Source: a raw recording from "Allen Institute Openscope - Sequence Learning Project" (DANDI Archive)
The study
Head-fixed mice on a running wheel passively watch three 2 s greyscale natural movie clips (A, B, C) while two-photon microscopy images four visual cortical areas at two depths each. Random-order sessions come before and after training with the fixed sequence A-B-C. The project asks whether cortical neurons come to predict a learned sequence, and whether this is common to several areas.

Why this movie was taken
It is one excerpt of many, not chosen for what it shows, from a random-order session after three recorded training sessions, 5 min in. Awake male mouse 684475 (108 days; Cux2-CreERT2;Camk2a-tTA;Ai93) has GCaMP6f in upper-layer excitatory neurons, brighter when a cell fires. Area LM, 265 µm deep, single plane. Left: fluorescence; right: dF/F against each pixel's median in this clip, 0% black to +19% white. Flickering speckle is noise. 142 frames, about 0.42 s apart (4 raw frames averaged), 0-59.26 s; 1.2 µm pixels; smoothed; motion-corrected by the authors. Stimuli change every 2 s from 0.8 s; grey screen starts at -1.2, 12.8, 16.8, 28.8 and 56.8 s. Recorded running speed is 0 cm/s throughout. Brief events are blurred by averaging, and steady brightness does not show in dF/F.

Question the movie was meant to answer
Which cells, if any, change brightness, when, and is there any relation to the clips or grey screen?

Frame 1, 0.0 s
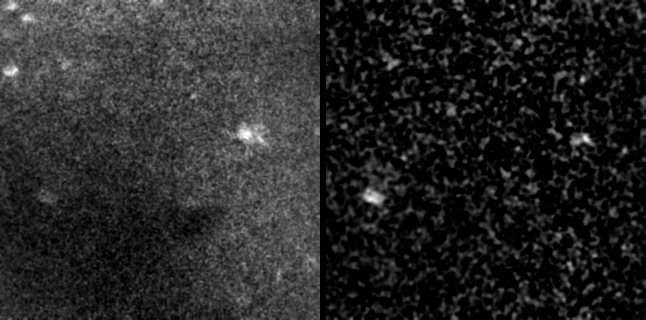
This is a thin plane through the upper layers of LM, a higher visual area that receives much of its drive from V1. The Cux2-lineage excitatory neurons here carry GCaMP6f: spikes open voltage-gated calcium channels, calcium binds the sensor, and the soma brightens, then fades over several hundred milliseconds as calcium is pumped out. Upper-layer pyramidal cells generally fire sparsely, held down by local inhibition, so most should be silent at any moment. The clips now come in random order after training on A-B-C, so the test is whether any cell follows a particular clip, a transition or the grey screen.

The mouse is stationary and has been viewing grey for 1.2 s, with the next clip due at 0.8 s. Most of the tissue is quiet, but two sites are above their own medians: a dim cell in the darker region, probably under a blood vessel that blocks light, and part of the brightest cell cluster on the opposite side. Calcium is therefore raised without a clip on screen. This could be spontaneous firing, a response to grey, or decay from earlier spikes; one frame cannot separate these. The bright cells in the far corner show no clear rise, so their brightness probably reflects resting calcium or sensor level.

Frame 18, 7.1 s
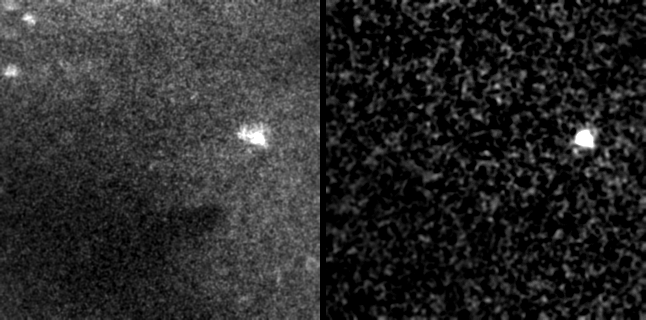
One neuron in the bright cluster is now firing much harder than before, probably a burst: the side of the cluster that was dimmer at rest has overtaken its steadily bright neighbour and fills its soma at the top of the dF/F range. The 6.8 s change to clip C did not start this. Calcium was climbing by 5.9 s, was high at 6.3 s and saturated by 6.7 s, all during clip A. The same cell was active earlier too: it rose at 2.5 s, before clip B began at 2.8 s, peaked at 2.9-3.4 s and faded to baseline by 5.0 s. Two slow waves of calcium, each starting late in one clip and running into the next, fit ongoing excitability or late features of clip A better than a clip-onset response.

A corner cell fired at 1.3-1.7 s, 0.5-0.9 s after grey gave way to clip A, and was near baseline at 2.5 s, so the corner cells are not merely bright at rest. The neuron just inward of the steadily bright cell at the tissue edge rose faintly at 4.2 s and more strongly, but briefly, at 5.5 s. The cell in the dark region had mostly faded by 1.3 s. Activity remains sparse and unsynchronised.

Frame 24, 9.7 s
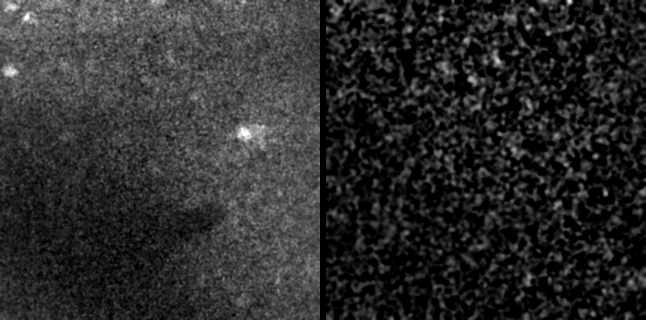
The burst has ended and the neuron has returned to its usual calcium level, leaving its steadily bright neighbour as the brightest part of the cluster again. Calcium stayed near the top of the range at 7.6, 8.0 and 8.4 s, halved by 8.8 s and was lost in the speckle by 9.2 s. GCaMP6f usually falls within several hundred milliseconds, so the cell probably kept spiking through much of clip C before pumps and exchangers cleared the calcium.

This elevated period overlaps the 6.8-8.8 s clip but began about a second before it, and the fall was under way by the 8.8 s change to clip B. Images of clip C may have prolonged the firing, but they did not start it; one long spontaneous bout would look the same. Repeats of clips A and C are needed. No cell shows a convincing response 0.9 s into clip B, so clip change alone does not reliably trigger this neuron.

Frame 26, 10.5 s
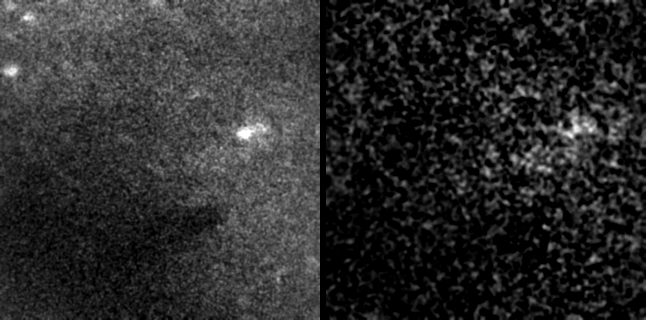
The tissue around the cluster is active again, but the neuron that burst at 7.1 s is not clearly the source. Calcium starts to rise by 10.1 s and is higher at 10.5 s, centred on the upper arm of the cluster about 12 µm from the burst soma, while that soma stays only slightly above baseline. A different cell, or processes lying against it, is therefore more likely, and the broad outline suggests something partly out of focus.

A diffuse, weaker rise also appears between the cluster and the vessel shadow at 10.5 s, beyond the general brightening of the field. With no clear soma outline, it is probably neuropil, the mixed calcium signal of many dendrites and axons, or an out-of-focus cell. Cells elsewhere keep their place and sharpness, so movement is an unlikely cause.

This activity begins about 1.3 s into clip B and before the 10.8 s change. That fits a later image feature or spontaneous firing better than an onset response. Clip order is random, so this one trial cannot show anticipation of the next clip.

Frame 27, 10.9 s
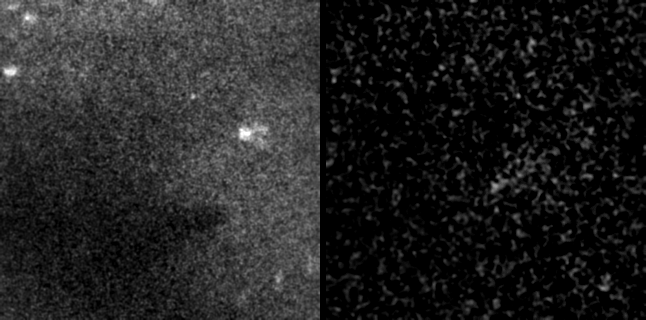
The calcium signal around the cluster's upper arm is lost, back within the speckle only 0.4 s after 10.5 s. GCaMP6f can fade this quickly after a few spikes, unlike the long 7.1 s event, so a short, weak bout remains plausible. dF/F also drops across much of the tissue at once. Bright cells keep their position and sharpness through the step, so the drop is a real loss of light rather than a visible shift of the tissue: fading neuropil calcium, or less stray light from the screen as the images change.

The diffuse signal between the cluster and the vessel shadow has also weakened, leaving a faint oblique streak toward the shadow, probably residual calcium in neuropil or a process.

One clip B has just followed another, about 0.1 s ago. This decline says little about the new presentation: even a prompt visual response would have had little time to build a sensor signal.

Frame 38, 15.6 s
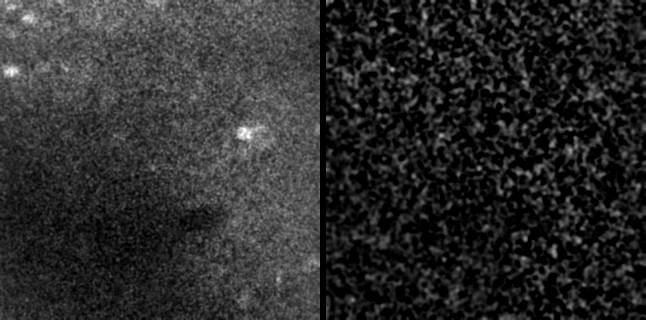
The burst-prone cluster neuron shows no convincing calcium rise through the rest of clip B, the 12.8-14.8 s grey screen and 0.8 s of the next clip B. Neither this grey onset nor the new clip drives it detectably, so grey onset is not a reliable trigger.

Other activity is brief and weak. At 11.8 s, an oblique streak beyond the cluster and a compact spot below it rise, and the streak matches a faint line in the fluorescence. It is probably calcium in a dendrite or axon. Both have faded by 12.6 s. The neuron inward of the steadily bright edge cell is faintly raised at 12.2-12.6 s, 1.4-1.8 s into clip B and still before grey. It was also faintly raised at 4.2 s, 1.4 s into the first clip B.

During grey, the tissue is quieter at 13.4 and 13.9 s. By 15.6 s, dF/F is diffusely higher without clear somata, possibly because the clip drives neuropil; in V1, neuropil responds to visual stimuli more reliably than single somata do (PMC5519560). A slight rise had begun by 14.7 s, about when the clip started, so a change of state remains possible. Cells stay in place and equally sharp, which speaks against a focal change.

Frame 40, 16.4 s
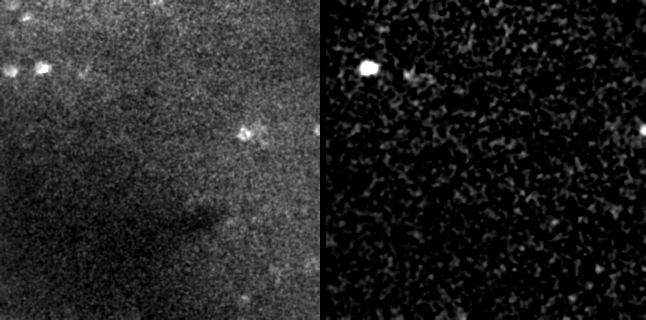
Two well-separated neurons, about 340 µm apart, have started firing almost together, the clearest sign so far of coordinated activity. One is the neuron just inward of the steadily bright cell at the tissue edge; faint before, it now rivals that neighbour and fills its soma at the top of the dF/F range. The other sits at the opposite edge, beyond the cluster. Both were only slightly raised at 16.0 s, so most of the calcium entered within about 0.4 s, probably from short bursts. A weaker rise beside the first cell could be another soma or its processes. The neighbour and the cluster stay near baseline, so a focal shift is unlikely.

The activity comes about 1.6 s into clip B. The inward neuron was also faintly active 1.4 s into the first clip B and 1.4-1.8 s into the third, though not in the second. A shared late image feature of clip B is therefore the leading explanation, with a strength that varies between repeats; spontaneous co-firing remains possible. Grey follows 0.4 s later, but the random order gives the mouse no cue for it. The diffuse rise at 15.6 s had already weakened by 16.0 s, so it was not sustained clip drive.

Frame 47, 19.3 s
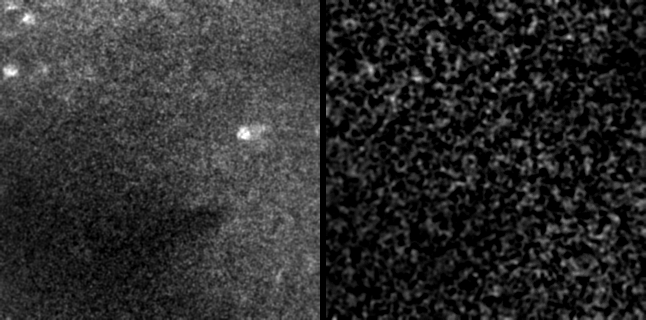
The paired activity has ended, and the two neurons cleared their calcium at different speeds. The cell at the far edge is back near baseline by 16.8 s, suggesting only a few spikes. The neuron inward of the steadily bright cell stays at the top of the range at 16.8 s, falls at 17.2 s, is faint at 17.7 s and gone by 18.5 s. That fits a stronger burst followed by calcium removal. Because it began late in clip B, grey onset did not start it, and neither cell keeps firing through grey.

The tissue is quiet during grey, then dF/F rises diffusely at 18.9 s and more at 19.3 s, just after clip C begins at 18.8 s. The field dims in grey and brightens within half a second of a clip without any visible change in cell position or sharpness, so the rise follows the stimulus. Neuropil input is plausible; stray screen light could add to it, because even the vessel shadow brightens a little. Both members of the pair are again slightly raised at 19.3 s, probably a few spikes or nearby neuropil rather than a second burst.

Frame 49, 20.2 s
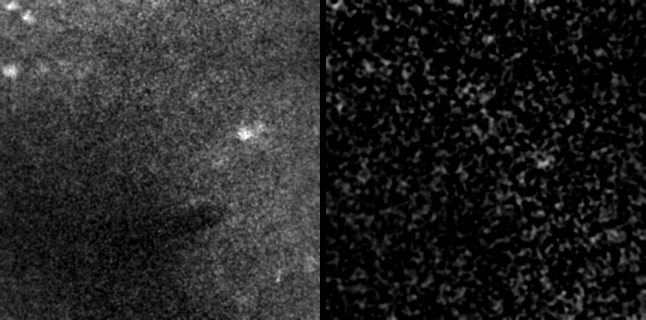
The diffuse, clip-period rise has not lasted: dF/F is still raised across the tissue at 19.8 s, then drops broadly by 20.2 s, 1.4 s into clip C. The cluster, the vessel shadow and the bright edge cells keep their place and sharpness through the drop, so the rise and fall follow the clip rather than a visible focal shift. In the first clip C, too, the field brightened to 7.6 s and dimmed at 8.0 s, which fits neuropil driven early in the clip, with a possible share of stray screen light.

Against that background, two local signals stand out. At 19.8 s a soma-sized spot rises at the tissue edge, between the steadily bright cell and the vessel shadow, then mostly fades by 20.2 s. This fits a neuron firing a few spikes about 1 s into the clip. At 20.2 s a small spot appears between the cluster and the shadow, matched by a faint patch in the fluorescence. It lies in the region of the diffuse 10.5 s signal, so the same weakly active or slightly out-of-focus cell may explain both. Neither follows clip onset closely, and the burst-prone cluster neuron shows no clear rise.

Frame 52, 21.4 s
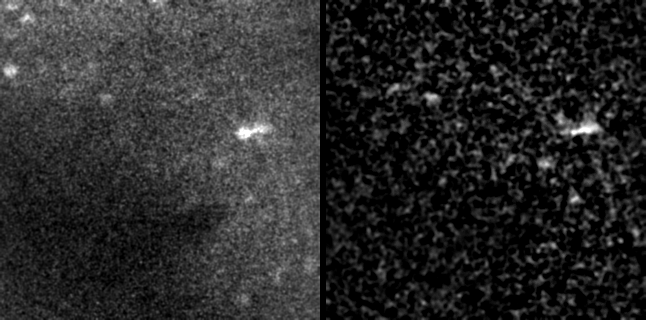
A structure in the upper arm of the cluster is firing hard, but it is not the neuron that burst at 7.1 s. The signal is a flat streak centred about 12 µm from that soma, which stays close to baseline, and it matches the place that rose at 10.5 s. It is probably a neighbouring cell or a thick process. It was near baseline at 21.0 s, so calcium climbed within about 0.4 s, roughly 0.2-0.6 s after clip B began at 20.8 s. The 10.5 s rise came 1.3-1.7 s into clip B, so the timing within the clip is not repeated.

Activity has spread since 20.6 s, when only a neuron at the tissue margin was clearly raised. A compact spot near the vessel shadow's tip was already raised at 21.0 s and persists. The weak spot between cluster and shadow returns, supporting a real cell, and a separate faint soma appears across the field beside the shadow. Shared clip drive is plausible, though spontaneous co-firing remains possible; other bright cells keep their place, so the shape of the streak is not explained by a shift of the whole plane.

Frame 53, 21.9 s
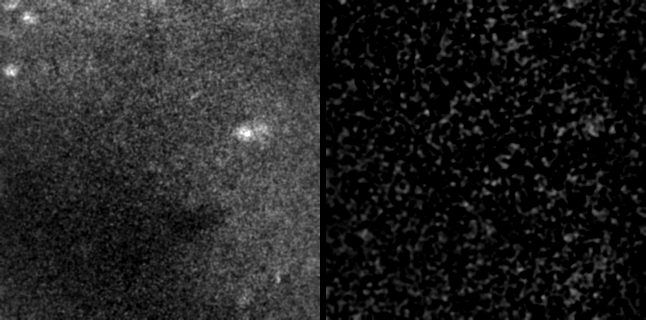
The active structure in the cluster's upper arm has lost most of its signal within 0.4 s, leaving only a faint patch about 1.1 s into clip B. GCaMP6f can fade this fast after a few spikes, and this event was far shorter than the bout at 6-9 s, so it was probably a brief burst.

The spots near the vessel shadow's tip, between cluster and shadow, and across the field vanish at the same step, while dF/F drops across the tissue. Several neurons that fired together for a moment, each with only a few spikes, would fade together like this. The diffuse drop repeats the fall seen at 20.2 s, 1.4 s into a clip, and suggests that shared input, with perhaps some stray screen light, has declined. The bright edge and corner cells keep their place and sharpness, so sideways movement does not explain the change; a very brief movement in depth cannot be fully excluded. Shared clip drive of these weak cells remains plausible but rests on one presentation.

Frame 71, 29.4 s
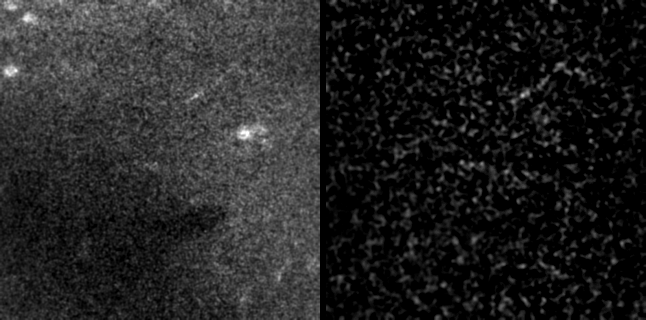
The two neurons that co-fired at 16.4 s are active together again at 24.4 s: the cell inward of the steadily bright edge neuron reaches the top of the dF/F range, and its partner at the opposite edge rises too, while the cluster stays near baseline. Both episodes fall 1.6 s into clip B, one followed by grey and one by clip A, so a late image feature of clip B is now a stronger explanation than chance co-firing, and the coming stimulus does not matter. The drive is not dependable: neither cell responds late in the clip Bs that began at 20.8 and 26.8 s. V1 neurons also answer natural movies in short episodes fixed in movie time, with variable strength (PMC8397750). Signals between the two cells at 24.4 s are probably other somata or processes. Both somata are back at baseline by 25.6 s.

A cell in mid-field, well away from the earlier spot between cluster and shadow, rises at 22.7 s and peaks at 23.1 s; its rise began before clip B restarted at 22.8 s. A compact spot near the shadow's tip rises at 28.6 s, late in clip B.

At 29.4 s, 0.6 s into grey, a bright oblique process above the cluster brightens modestly. It is not the streak of 11.8 s, which lay over 100 µm away, so no relation to the stimulus can be drawn from it.

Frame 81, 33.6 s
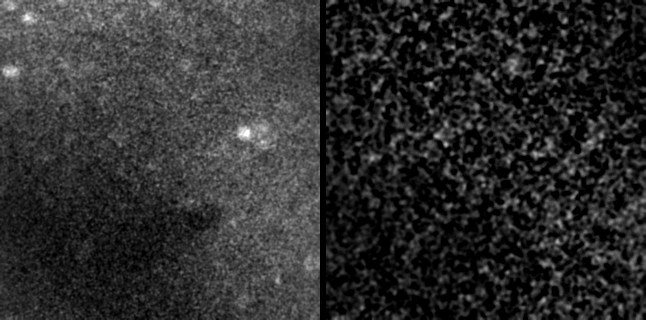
The neuron inward of the steadily bright edge cell fires again at 32.4 s, its third clear burst 1.6 s into clip B, after those at 16.4 and 24.4 s, though only about half as strong. Its calcium is falling by 32.8 s and cleared by 33.6 s. The same clip at the same moment favours a late image feature of clip B. A slow intrinsic rhythm could also give the 8 s spacing, but it would not explain the faint late rises in the first and third clip B. Its partner does not fire at 32.4 s, so the two cells share this drive only on some repeats; the edge spot at 32.8 s is a different cell, far from the partner.

Other cells fire sparsely around the grey screen. A neuron near the tissue margin beyond the vessel's tip is raised at 30.3 s, peaks at 30.7 s, just before grey ends, and stays raised until 31.9 s, so grey onset did not trigger it promptly and clip B did not start it. A faint cell deep in the shadow, not the one seen at 0 s, is raised at 30.7 s. A corner cell rises modestly at 31.5 s, 0.7 s into clip B.

By 33.6 s, 0.8 s into clip C, dF/F is diffusely higher, as at the same point of the 18.8 s clip C. Cell positions and sharpness are unchanged, so clip-driven neuropil, perhaps with stray screen light, is likelier than a focal shift.

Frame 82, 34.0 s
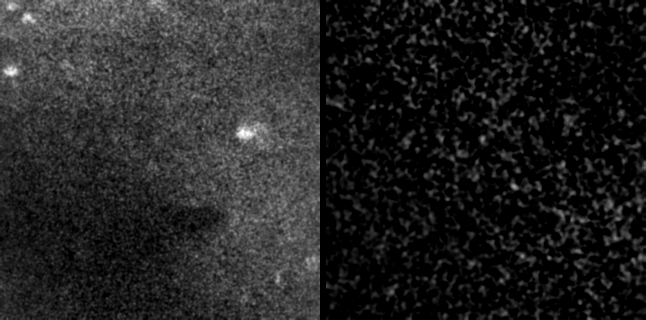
No neuron shows a convincing calcium rise 1.2 s into clip C; instead, the diffuse signal of 33.6 s has collapsed across almost the whole tissue within 0.4 s. The same thing happened in the 18.8 s clip C, when the field was bright about 1 s in and dim by 1.4 s, and more weakly in the 6.8 s clip C. The bright cells and the vessel shadow keep their place and sharpness through the drop, so the fall is tied to the clip rather than to a visible movement of the tissue.

Dendrites and axons probably lose calcium together here as a shared input, strong early in clip C, fades. In V1, neuropil responses to visual stimuli are reliable and coherent over at least 200 µm (PMC5519560), which would suit so wide a change. Because even the shaded tissue dims, blurred light from above or stray light from the screen may contribute; fluorescence alone cannot divide these.

The neuron inward of the steadily bright edge cell remains quiet, as expected this early in a clip if it fires only about 1.6 s in.

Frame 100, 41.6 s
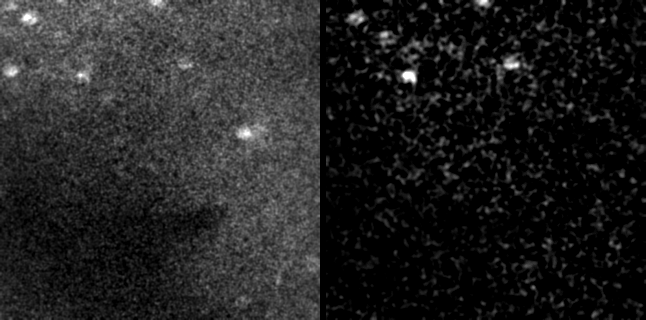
Several neurons around and beyond the steadily bright edge cell are firing together, 0.8 s into the clip A that began at 40.8 s. The strongest fills its soma at the top of the dF/F range; it lies about 50 µm further into the tissue than the neuron that burst at 16.4, 24.4 and 32.4 s, which stays silent. This is therefore a different cell, and that neuron's late clip B timing stands. A second cell lies further toward the cluster, and a third at the tissue margin was already active at 40.8 s, as clip A began. All were quiet at 40.3 s. The cluster stays near baseline, so shared input is likelier than movement, although one co-firing episode could be spontaneous.

Other cells took turns before this. The neuron in the extreme corner burst at 34.5 s, 1.7 s into clip C, while the inward neuron rose weakly. At 35.7 s, 0.9 s into clip A, a mid-field soma and a cell just below the cluster fired together, and an edge cell near the bright ones followed at 36.1 s. The other corner cell burst at 37.0 s, again at 38.2 s, late in clip B, and cleared only by 40.3 s before another rise at 40.8 s. These repeated bouts began at several points in clips A and B, which argues against a simple clip-onset response.

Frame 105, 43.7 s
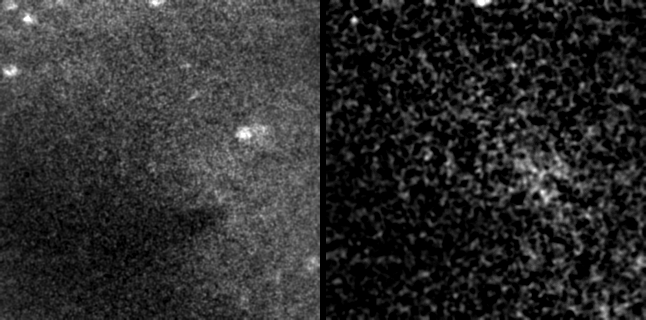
A neuron at the tissue margin has taken over as the most active cell, as the group seen at 41.6 s falls silent. That margin cell was active from 40.8 to 41.6 s, dropped to baseline at 42.0 s, rose again at 42.4 s, then saturates the dF/F range at 42.9 and 43.3 s and is fading at 43.7 s, consistent with a second, stronger burst. The new rise began at 42.4 s, late in clip A, so clip C, which started at 42.8 s, did not trigger it; late drive from clip A or a spontaneous bout is more likely.

The strongest earlier cell clears most of its calcium by 42.0 s, while a separate soma nearer the shadow rises briefly at 42.4 s. The corner cell decays from its 40.8 s rise until 42.4 s and rises again at 42.9 s, just as the clip changes and too early for much of a visual response.

From 43.3 s, a diffuse rise builds between the cluster and the shadow's tip, well above the general brightening of the field. It has no single soma outline and includes the region active at 10.5 s, so it is probably local neuropil or blurred cells. The wider rise comes 0.9 s into clip C, as at 19.8 and 33.6 s, and the tissue stays in place, which supports shared clip drive.

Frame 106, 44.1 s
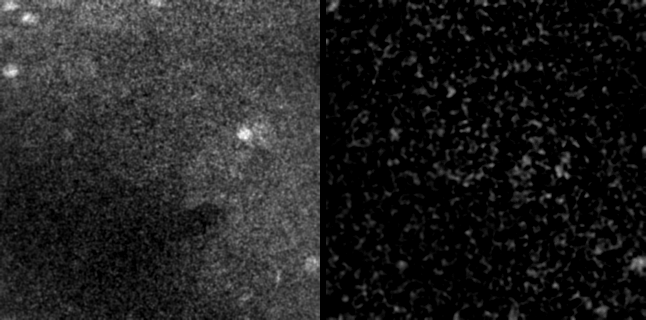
The diffuse signal between the cluster and the vessel shadow's tip has mostly collapsed within 0.4 s, about 1.3 s into clip C, as dF/F falls across nearly the whole tissue. The 18.8 and 32.8 s presentations of clip C ended their diffuse rise at the same point, 1.2-1.4 s in. Bright cells and the shadow keep their position and sharpness at this step. A signal that follows the clip so closely is better explained by fading shared neuropil input, with a possible share of stray screen light, than by chance movement.

The margin neuron has lost most of its dF/F signal, consistent with calcium clearance after its 42.9-43.3 s burst. The small signal of the nearer corner cell is gone too, while the extreme-corner neuron is faintly raised.

A soma at the edge beyond the cluster stands out modestly against this fall, and was already slightly raised at 43.7 s, so it is probably firing a few spikes. It lies about 160 µm from the partner cell active at 16.4 and 24.4 s and is a different neuron. The burst-prone cluster neuron remains near baseline.

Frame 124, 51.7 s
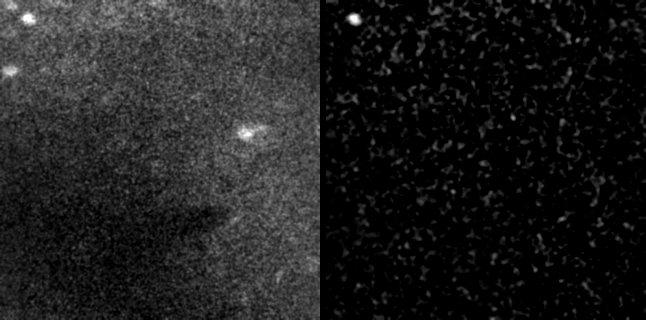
One of the bright corner neurons is firing again 0.9 s into clip A, standing out while the tissue falls quiet. It was raised at 47.9 s, saturated the range from 48.8 to 49.6 s and had fallen by 50.4 s, when its neighbour nearer the extreme corner saturated instead; by 51.7 s that neighbour is back near baseline. They are two separately active cells. The first saturated before clip C began at 48.8 s, so its bouts fit raised excitability or drive by clip A rather than an onset response to C. The extreme-corner cell fired 1.6 s into clip C, as it did strongly at 34.5 s (1.7 s) and faintly at 20.2 and 44.1 s (1.3-1.4 s). A late feature of clip C may drive it.

Elsewhere, a soma beside the shadow was active at 45.4 s, and the inward neuron rose weakly at 46.2 s, 1.4 s into clip B, close to its usual moment. A compact spot near the shadow's tip was raised at 48.8-49.6 s. The edge soma beyond the cluster peaked at 46.7-47.1 s, across a change from clip B to A, then was raised again at 48.3, 49.2 and 50.4 s. Its ring shape fits GCaMP6f excluded from the nucleus, and its loss now fits calcium clearance. The burst-prone neuron shows no dF/F rise.

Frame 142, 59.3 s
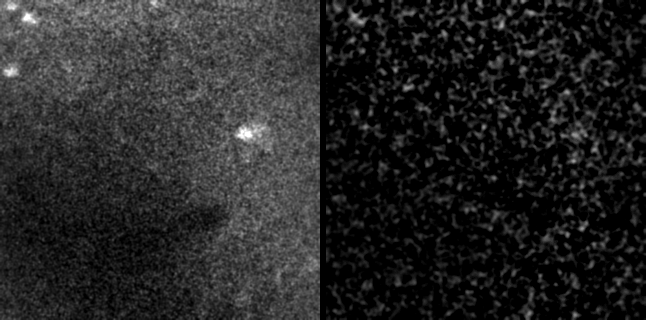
The neuron inward of the steadily bright edge cell has fired twice more and gone quiet. In clip B it rose from 53.8 s, peaked at 54.6 s, 1.8 s in, and was near baseline at 55.5 s. In the next clip, C, it rose at 56.3 s and saturated its soma's dF/F at 56.7 s, 1.9 s in; calcium had cleared by 57.6 s, mid-grey. It has now risen late in seven of eleven clip Bs, four of them strongly, and never late in clip A. That makes clip B drive likely, with variable strength, though the last clip C shows the preference is not exclusive. Grey did not trigger it.

A separate soma beyond the shadow's tip was raised at 54.2 s, then from 55.5 s to a peak at 55.9 s, 1.1 s into clip C. A cell cut off by the tissue edge fired at 52.5-53.8 s, starting late in clip A. The corner cell peaked at 52.1 s and had ended by 53.0 s. The extreme-corner neuron was raised at 56.3 s, again late in clip C. During grey, a spot near the shadow's tip rose briefly at 57.2 s.

Now, 0.5 s into clip A, dF/F is modestly higher, including the corner cell and the cluster. The field began to brighten at 58.4 s, still in grey, so this clip did not start it. Firing stayed sparse throughout.

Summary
In this upper-layer LM plane, excitatory neurons stay mostly silent and fire in brief, sparse bouts; GCaMP6f reports the calcium each bout admits, and most signals clear within about 1-2 s. A cluster neuron was active from about 2.5 to 4.6 s and from 5.9 to 8.8 s, with its strongest burst starting before the 6.8 s clip change, and not convincingly afterwards; the 21.4 s event beside it came from another structure. The neuron inward of the steadily bright edge cell burst at 16.4, 24.4, 32.4 and 54.6 s, each 1.6-1.8 s into clip B, and at 56.7 s, late in clip C. A distant partner joined the first two bursts. A different local group fired at 41.6 s, a margin neuron at 40.8-41.6 and 42.9-43.3 s, and one corner neuron repeatedly from 37 to 52 s. The extreme-corner neuron fired late in clip C at 34.5, 50.4 and 56.3 s. Diffuse dF/F rose early in clips B and C, fell late in clip A and fell in early grey. Tissue position and sharpness stayed stable, so brain movement is not needed to explain this.

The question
Largely yes for which cells and when; in part for the stimulus. The inward neuron is related to clip B: it rose late in seven of eleven presentations, four strongly, never late in clip A, and more than expected if labels were shuffled (p about 0.03). A cell at the same place in recordings of this field at 101 days, before training, and at 109 days showed the same late response to B (p about 0.006 and below 0.001), and so did the partner's position. The drive is therefore probably sensory and did not need the training. Other strong bursts have no proven relation, though the extreme-corner cell may prefer late clip C. No neuron followed every clip change, and no consistent burst followed grey onset; grey was usually quiet, with exceptions at 0 and 30.7 s. The order was random here, and these data do not show sequence prediction or its presence in other areas.

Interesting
1. The inward neuron and its partner respond about 1.6 s into clip B on only some repeats. A late image feature may drive them, gated by excitability or gaze. V1 neurons similarly answer movies in episodes fixed in movie time but variable in gain (PMC8397750). Confidence in clip B drive is high, in the cause of failures low. Aligning all trials with pupil position and arousal would test it.

2. The diffuse signal follows clip identity in this field on three days: C peaks about 0.8 s in, B is raised at 0.4-1.2 s, A falls late. Neuropil can respond to visual stimuli more reliably than somata (PMC5519560), but the shaded tissue changes too, so blurred fluorescence or stray screen light may contribute. Confidence in the clip relation is high, in a neural origin moderate. Imaging with the laser off during the clips would separate them.

3. Neighbouring corner cells fire at different times: one in long bouts through several clips, the other briefly late in clip C. They may have separate feature preferences despite their closeness. Confidence is high that they are separately active, low to moderate for the clip C preference. Trial-by-trial responses over the whole session, against shuffled labels, would test it.

